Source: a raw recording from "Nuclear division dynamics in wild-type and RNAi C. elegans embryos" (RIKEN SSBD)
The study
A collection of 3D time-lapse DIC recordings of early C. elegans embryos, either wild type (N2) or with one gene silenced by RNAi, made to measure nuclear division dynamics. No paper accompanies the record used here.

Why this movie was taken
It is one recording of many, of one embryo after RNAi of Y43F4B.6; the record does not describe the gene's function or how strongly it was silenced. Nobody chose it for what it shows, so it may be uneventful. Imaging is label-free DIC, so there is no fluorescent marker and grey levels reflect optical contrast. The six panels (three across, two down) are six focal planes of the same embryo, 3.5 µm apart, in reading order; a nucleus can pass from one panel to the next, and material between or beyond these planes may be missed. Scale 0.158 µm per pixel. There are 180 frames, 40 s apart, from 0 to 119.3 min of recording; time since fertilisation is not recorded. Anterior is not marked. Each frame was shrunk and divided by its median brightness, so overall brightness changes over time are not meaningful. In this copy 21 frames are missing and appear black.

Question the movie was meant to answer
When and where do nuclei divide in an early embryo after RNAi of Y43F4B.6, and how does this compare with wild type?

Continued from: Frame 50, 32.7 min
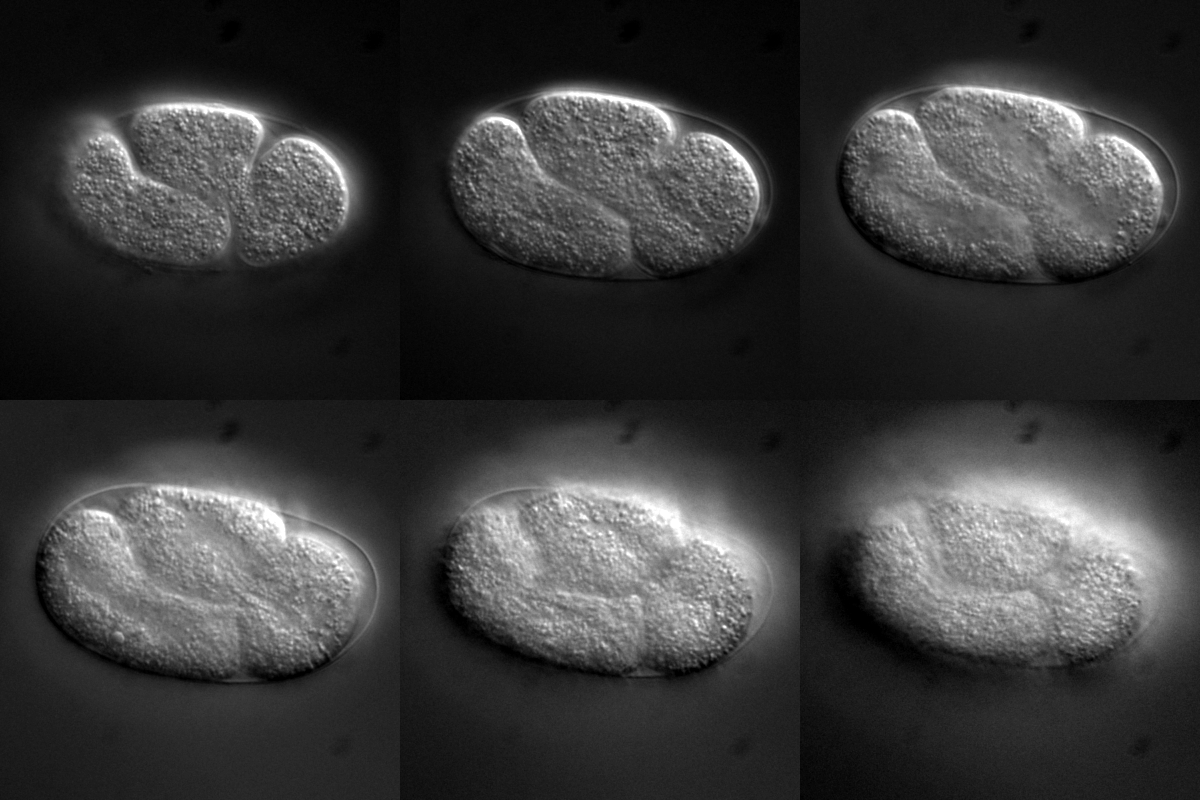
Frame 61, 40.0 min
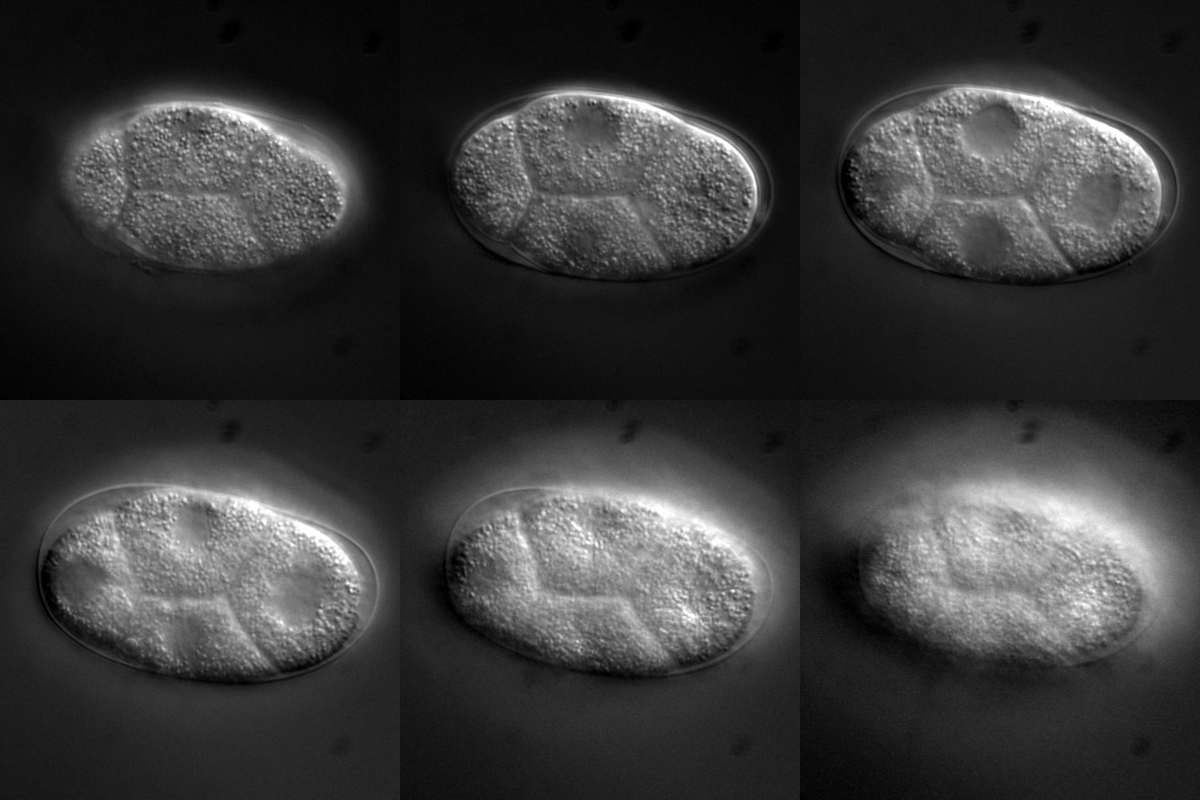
P1 has completed its division, and all four cells, ABa, ABp, EMS and P2, are now in interphase. At 34.0 min P1 is pinching near its posterior end, cutting off a smaller P2 from the longer EMS under ABp, and by 35.3 min a boundary separates them. AB's furrow was first seen at 30.7 min and P1's appears after 32.7, so the lag is still about 2 to 3 min, as in wild type.

Irregular clear zones become round, larger nuclei by 38.7 min, fitting envelope reassembly and nuclear import. ABp's nucleus moves roughly 5 µm from near ABa toward the dorsal cortex; P2's lies slightly deeper. None shows breakdown.

The cells also flatten together, and the ABa-ABp cleft disappears between 35.3 and 38.7 min, probably as mitotic cortical tension falls and cadherin adhesion spreads the contacts. ABp and EMS now touch P2 while ABa does not. In wild type these contacts let P2 send Notch signals to ABp and Wnt signals to EMS.

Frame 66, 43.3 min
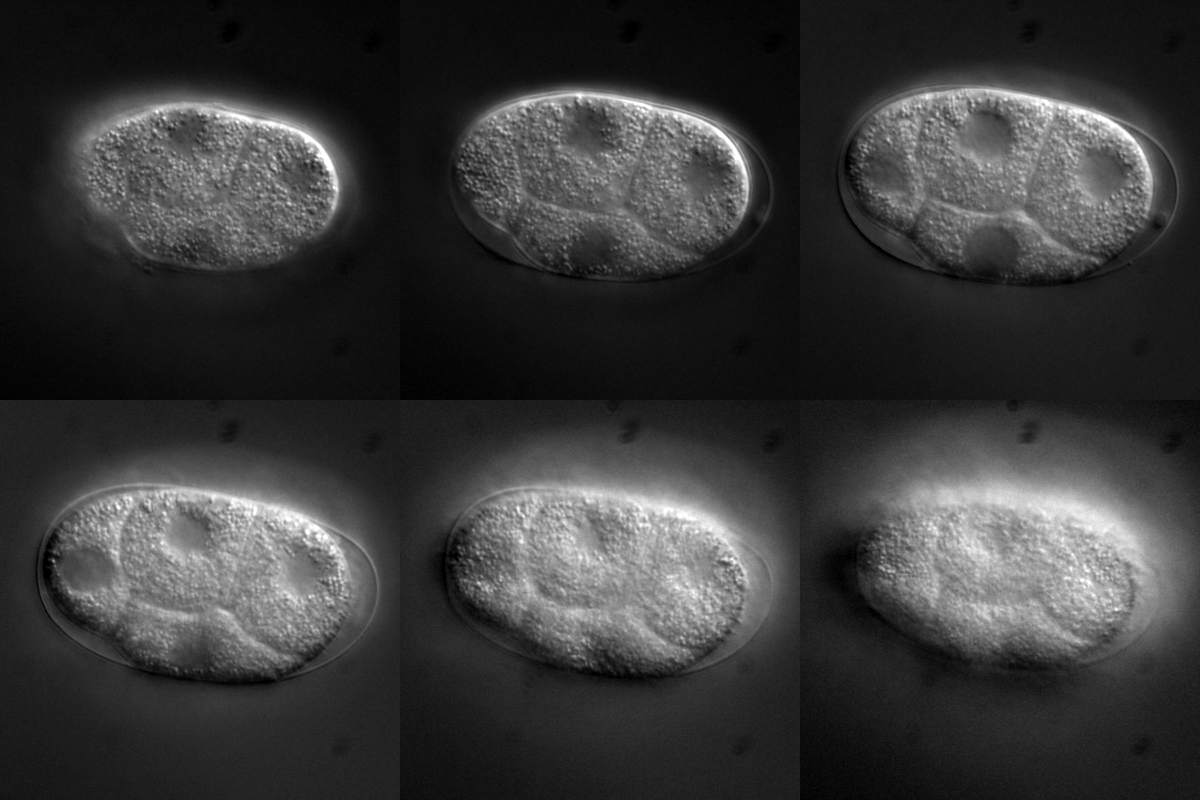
The four cells are late in interphase, probably preparing for mitosis, but none has divided. The ABp nucleus is clear in more focal planes and shifts slightly inward from the dorsal cortex, fitting continued growth and centring. ABa's nucleus moves about 3 µm dorsally, EMS's shifts 1-2 µm ventrally, and P2's becomes a crisp disc one plane deeper. All four keep recognisable outlines, so nuclear envelope breakdown is not evident.

The cells are also rearranging their contacts. The ABa-ABp boundary, faint at 40.0 min, is a continuous straight line by 42.0, while ABp's contact with P2 bows outward in the deeper middle planes. EMS extends anteriorly beneath ABa, making their boundary shallower. Gaps open at the anterior pole and along the ventral side near P2. Rising cortical tension before mitosis could explain the rounding and gaps, working against the earlier flattening. ABp and EMS still touch P2, so both signalling contacts persist. In wild type, ABa and ABp divide first, nearly together.

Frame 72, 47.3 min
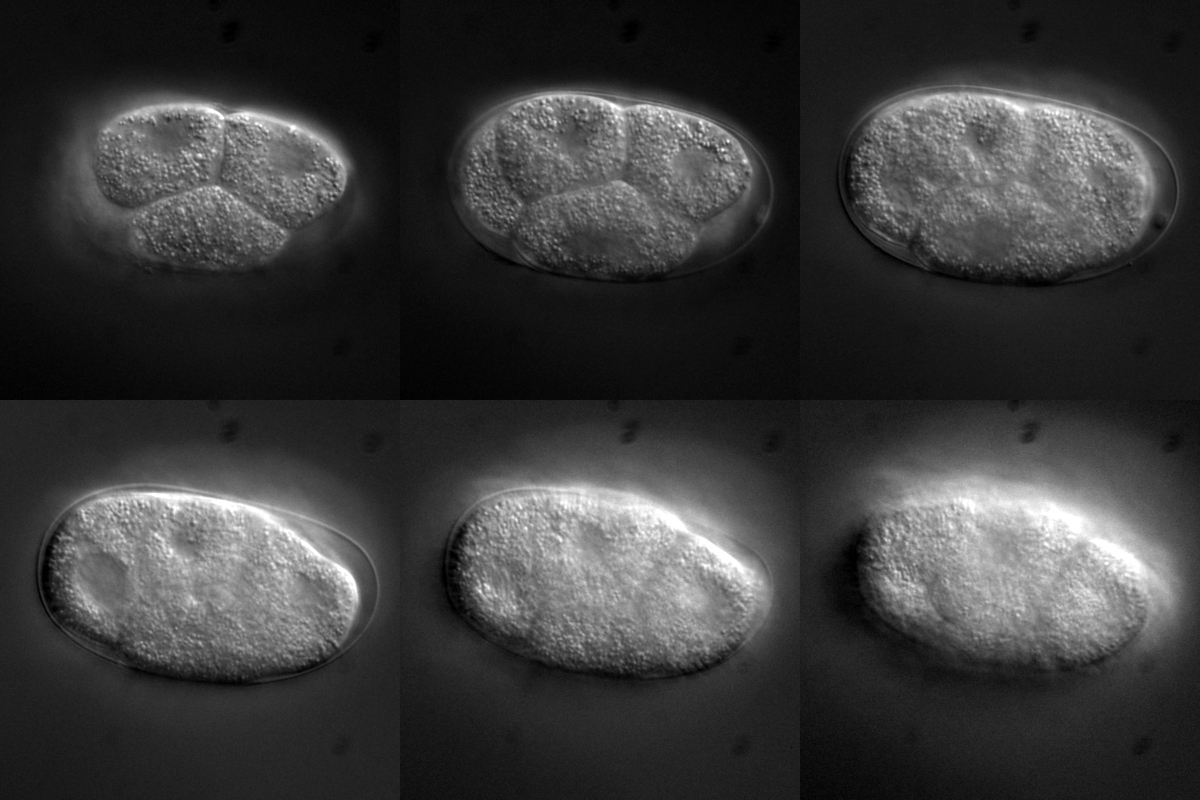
ABa and ABp have entered mitosis roughly together, EMS is following, and P2 still lags. The two AB nuclei shrink and lose their sharp edges around 44.7 min, fitting envelope breakdown. EMS keeps a crisp disc until 46.0 min, then granules invade it by 46.7, so it trails by roughly 1 to 2 min. P2's nucleus remains outlined at 47.3. This order matches wild type.

By 47.3 min, ABa has smooth zones in both upper and deep planes with granular cytoplasm between, so its spindle probably lies along the optical axis, the embryo's left-right axis, perhaps in anaphase. ABp's is less clear, and no completed furrow is visible.

Meanwhile the cells round up, cutting sharp clefts near the upper surface. The ABa-ABp boundary moves about 2 µm posteriorly there but several micrometres anteriorly in deep planes. This tilt could be the start of the chiral skew seen in wild type, where left-side daughters shift anteriorly.

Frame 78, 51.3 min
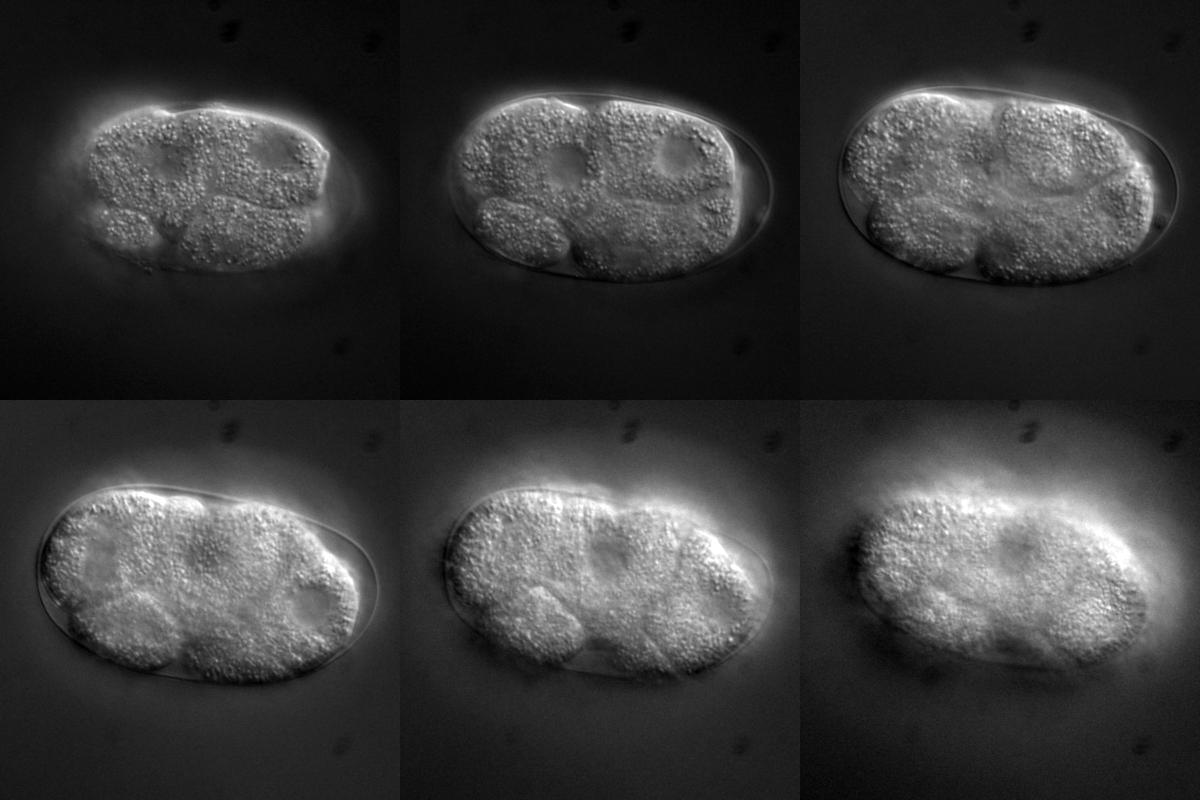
The embryo is passing from four cells to probably seven, as ABa, ABp and EMS divide while P2 only now enters mitosis. ABa and ABp cleave first: a dorsal cleft near the anterior end appears in deep planes at 48.0 min, and smooth nuclei re-form from about 49.3. By 51.3 each has one nucleus in upper planes and one deeper, confirming spindles roughly along the left-right axis.

The deep daughters both lie about 6 µm further anterior than their shallow sisters, strengthening the case for the chiral skew. In wild type, rotating actomyosin flows turn both ABa and ABp during cleavage by roughly 25° (PMC7394549), and ABal and ABpl are the anterior-shifted pair, so the deep side is probably left.

EMS furrows ventrally by 50.0, pinching off posterior E from anterior MS. This anterior-posterior cut fits a spindle oriented by P2's Wnt and Src-dependent signals. Neither daughter has a crisp nucleus yet.

P2's nucleus loses its outline around 50 to 51 min, probably envelope breakdown, but P2 shows no furrow. The sequence still resembles wild type.

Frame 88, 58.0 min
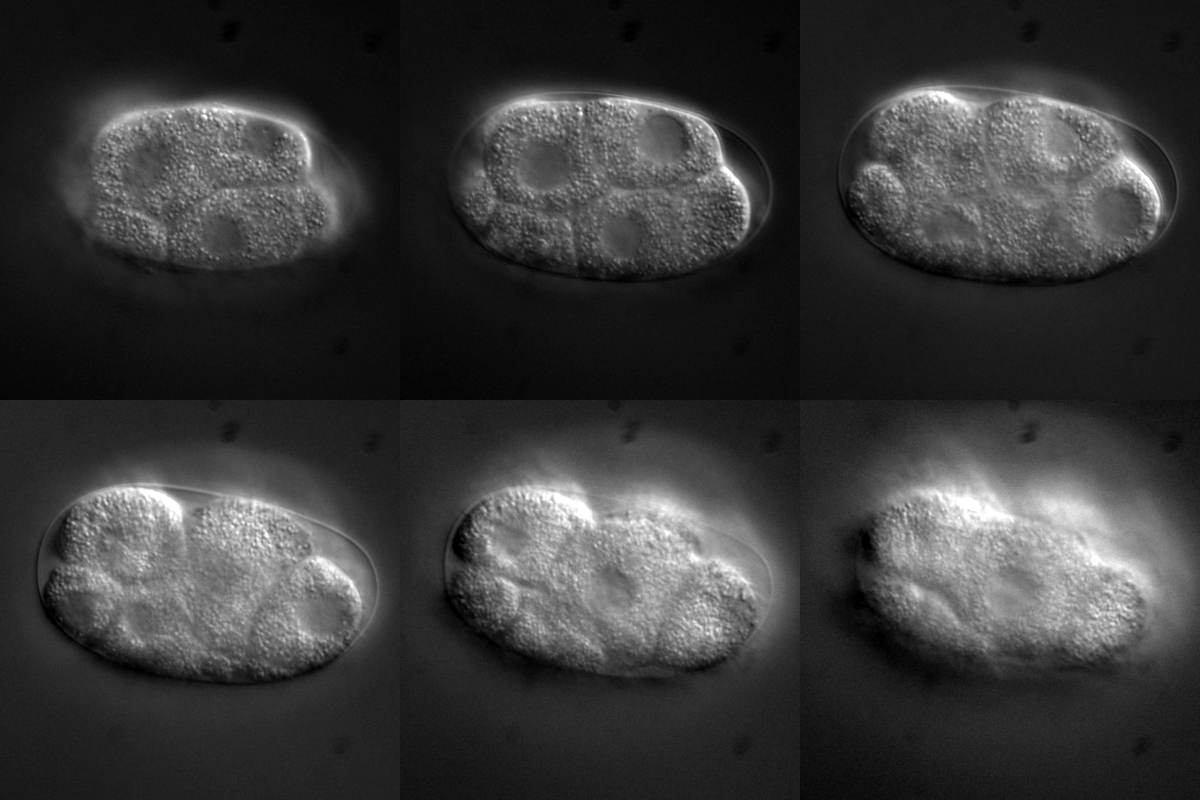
P2 has completed its delayed division, giving an embryo of probably eight cells: four AB descendants, MS, E, C and P3. P2's posterior end is still undivided at 52.7 min. By 54.7 a cleft cuts off a small cell beside E, and a larger, deeper cell then rounds up dorsally. The small ventral-posterior cell is probably P3 and the larger one C. This unequal cleavage fits P2's PAR polarity, which in wild type also places P3 against E. P2's furrow trails the EMS furrow by about 3 to 5 min.

MS and E re-form nuclei, faint at 54.7 min and clear by 56.0 to 58.0. C shows a small, sharp nucleus by 56.0, P3 a fainter patch by 58.0.

The AB daughters are in interphase, their nuclei enlarging without visible breakdown. ABal's nucleus also reaches one plane higher as that cell bulges into the anterior gap. Deep clefts around ABal and C at 58.0 min probably reflect cortical tension separating rounded cells. The lineage order still resembles wild type.

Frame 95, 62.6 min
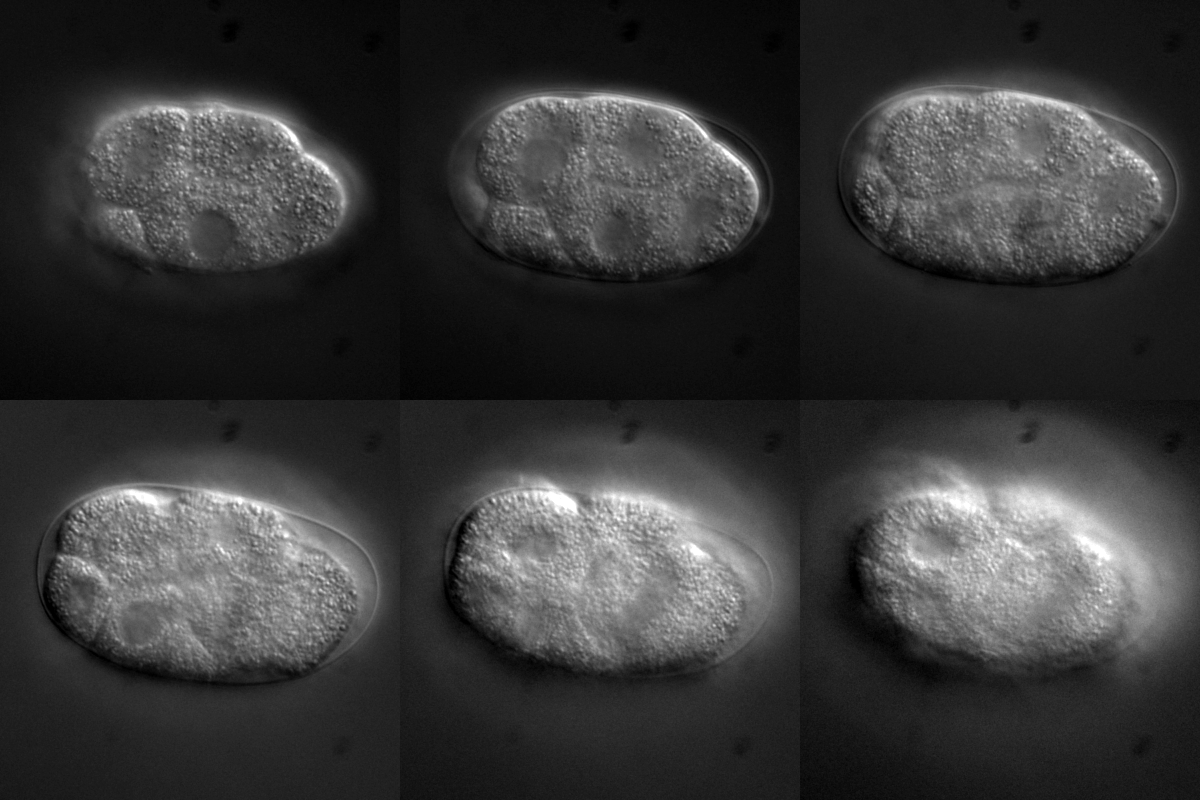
The four AB descendants are finishing interphase together and entering mitosis, while MS, E, C and P3 stay behind. ABar's and ABpr's nuclei are distinct until about 61 to 62 min, but by 62.6 both are pale with soft edges, and ABal's is similarly blurred. ABpl, the deepest, keeps a large round nucleus to 62.0 and has lost it by 62.6. All four therefore approach or begin envelope breakdown within about a minute, about 18 min after the previous AB round, though no spindle or furrow is visible. By contrast MS and E keep crisp nuclei, and C's has enlarged, as expected of slower non-AB lineages in wild type.

Before this the cells compacted: the clefts around ABal and C shrink, and ABal spreads along the anterior pole into the uppermost planes. Reduced cortical tension and stronger adhesion could explain this. ABpl's nucleus shifts roughly 5 to 6 µm anteriorly and sinks to the deepest plane, while C's moves a plane deeper behind it. ABpl also moves anteriorly in wild type, so this extends the left-right asymmetry. MS's nucleus rises a plane as E's sinks.

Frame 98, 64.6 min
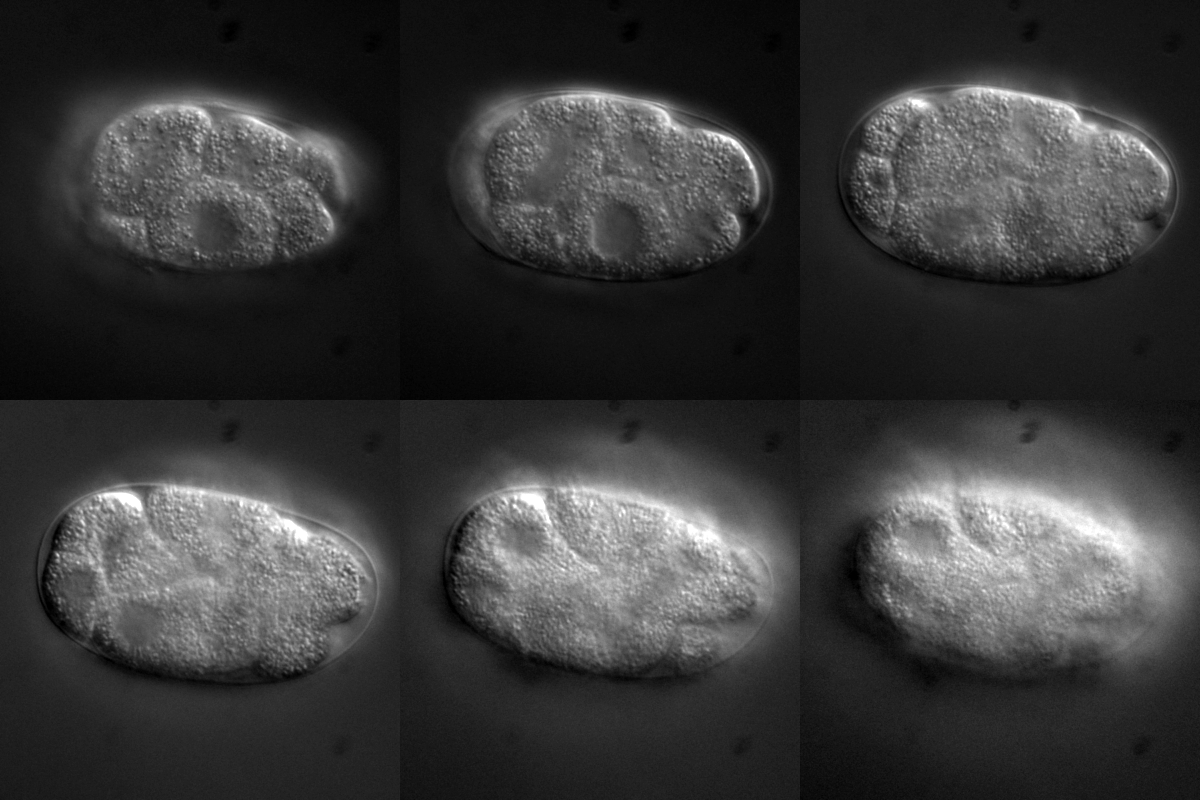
The AB cells have now entered mitosis in earnest, and ABal is already cleaving. At 63.3 min its anterior cortex is still rounded. A small notch opens at the anterior pole by 64.0 min and becomes a deep cleft through several planes by 64.6. Because the notch cuts in near ABal's former nuclear position, it is probably a cytokinetic furrow rather than a gap between neighbours, though it does not yet visibly cross the cell. This implies ABal's envelope had already broken down by about 62.6 min.

In ABpr the clear zone loses its round outline and stretches obliquely, probably as a spindle forms, while ABar's fades among the yolk granules. ABpl, whose nucleus had gone by 62.6 min, shows no new nucleus, fitting a cell still in mitosis.

MS, E and C keep distinct interphase nuclei, and P3's faint one persists; E's now reaches about one plane higher. Clefts bounding MS and C sharpen, probably because their mitotic AB neighbours are stiffening and rounding. The AB-first order still resembles wild type.

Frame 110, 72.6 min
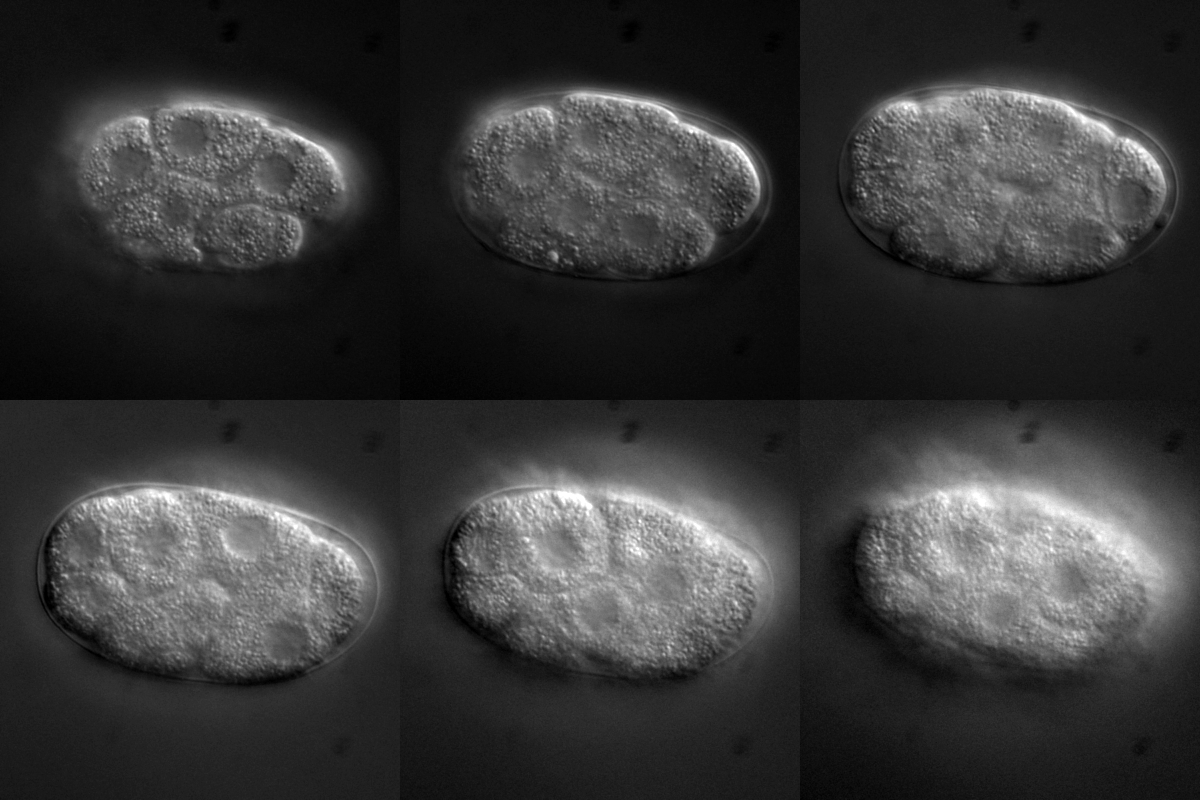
The AB lineage has finished this round of division, and MS and then E have followed, bringing the embryo to about 14 cells. AB nuclei are re-forming by 68.6 min. By 72.6 min eight can probably be counted through the depth, growing rounder as interphase resumes. Two lie on either side of the anterior cleft, supporting its identification as ABal's cytokinetic furrow.

MS keeps a crisp nucleus at 66.0 min, but by 68.6 it has lost it and stretched along the long axis, fitting anaphase. A boundary cuts it in two by 70.0, and both daughters, MSa and MSp, have nuclei by 72.6. MS thus trails ABal's furrow by roughly 5 min, the AB-before-MS order of wild type.

E trails MS by about 2 min. Its nucleus is distinct at 68.6 min and fades around 70; by 70.6 a clear band stretches along the posterior-ventral cell, and by 72.0 a furrow cuts it. Two small nuclei about 10 µm apart then re-form, the more anterior and ventral one probably Ea, the posterior, deeper one Ep. C keeps a large, sharp nucleus that shifts about 5 µm anteriorly, probably as its neighbours rearrange. P3 keeps its nucleus and shows no furrow.

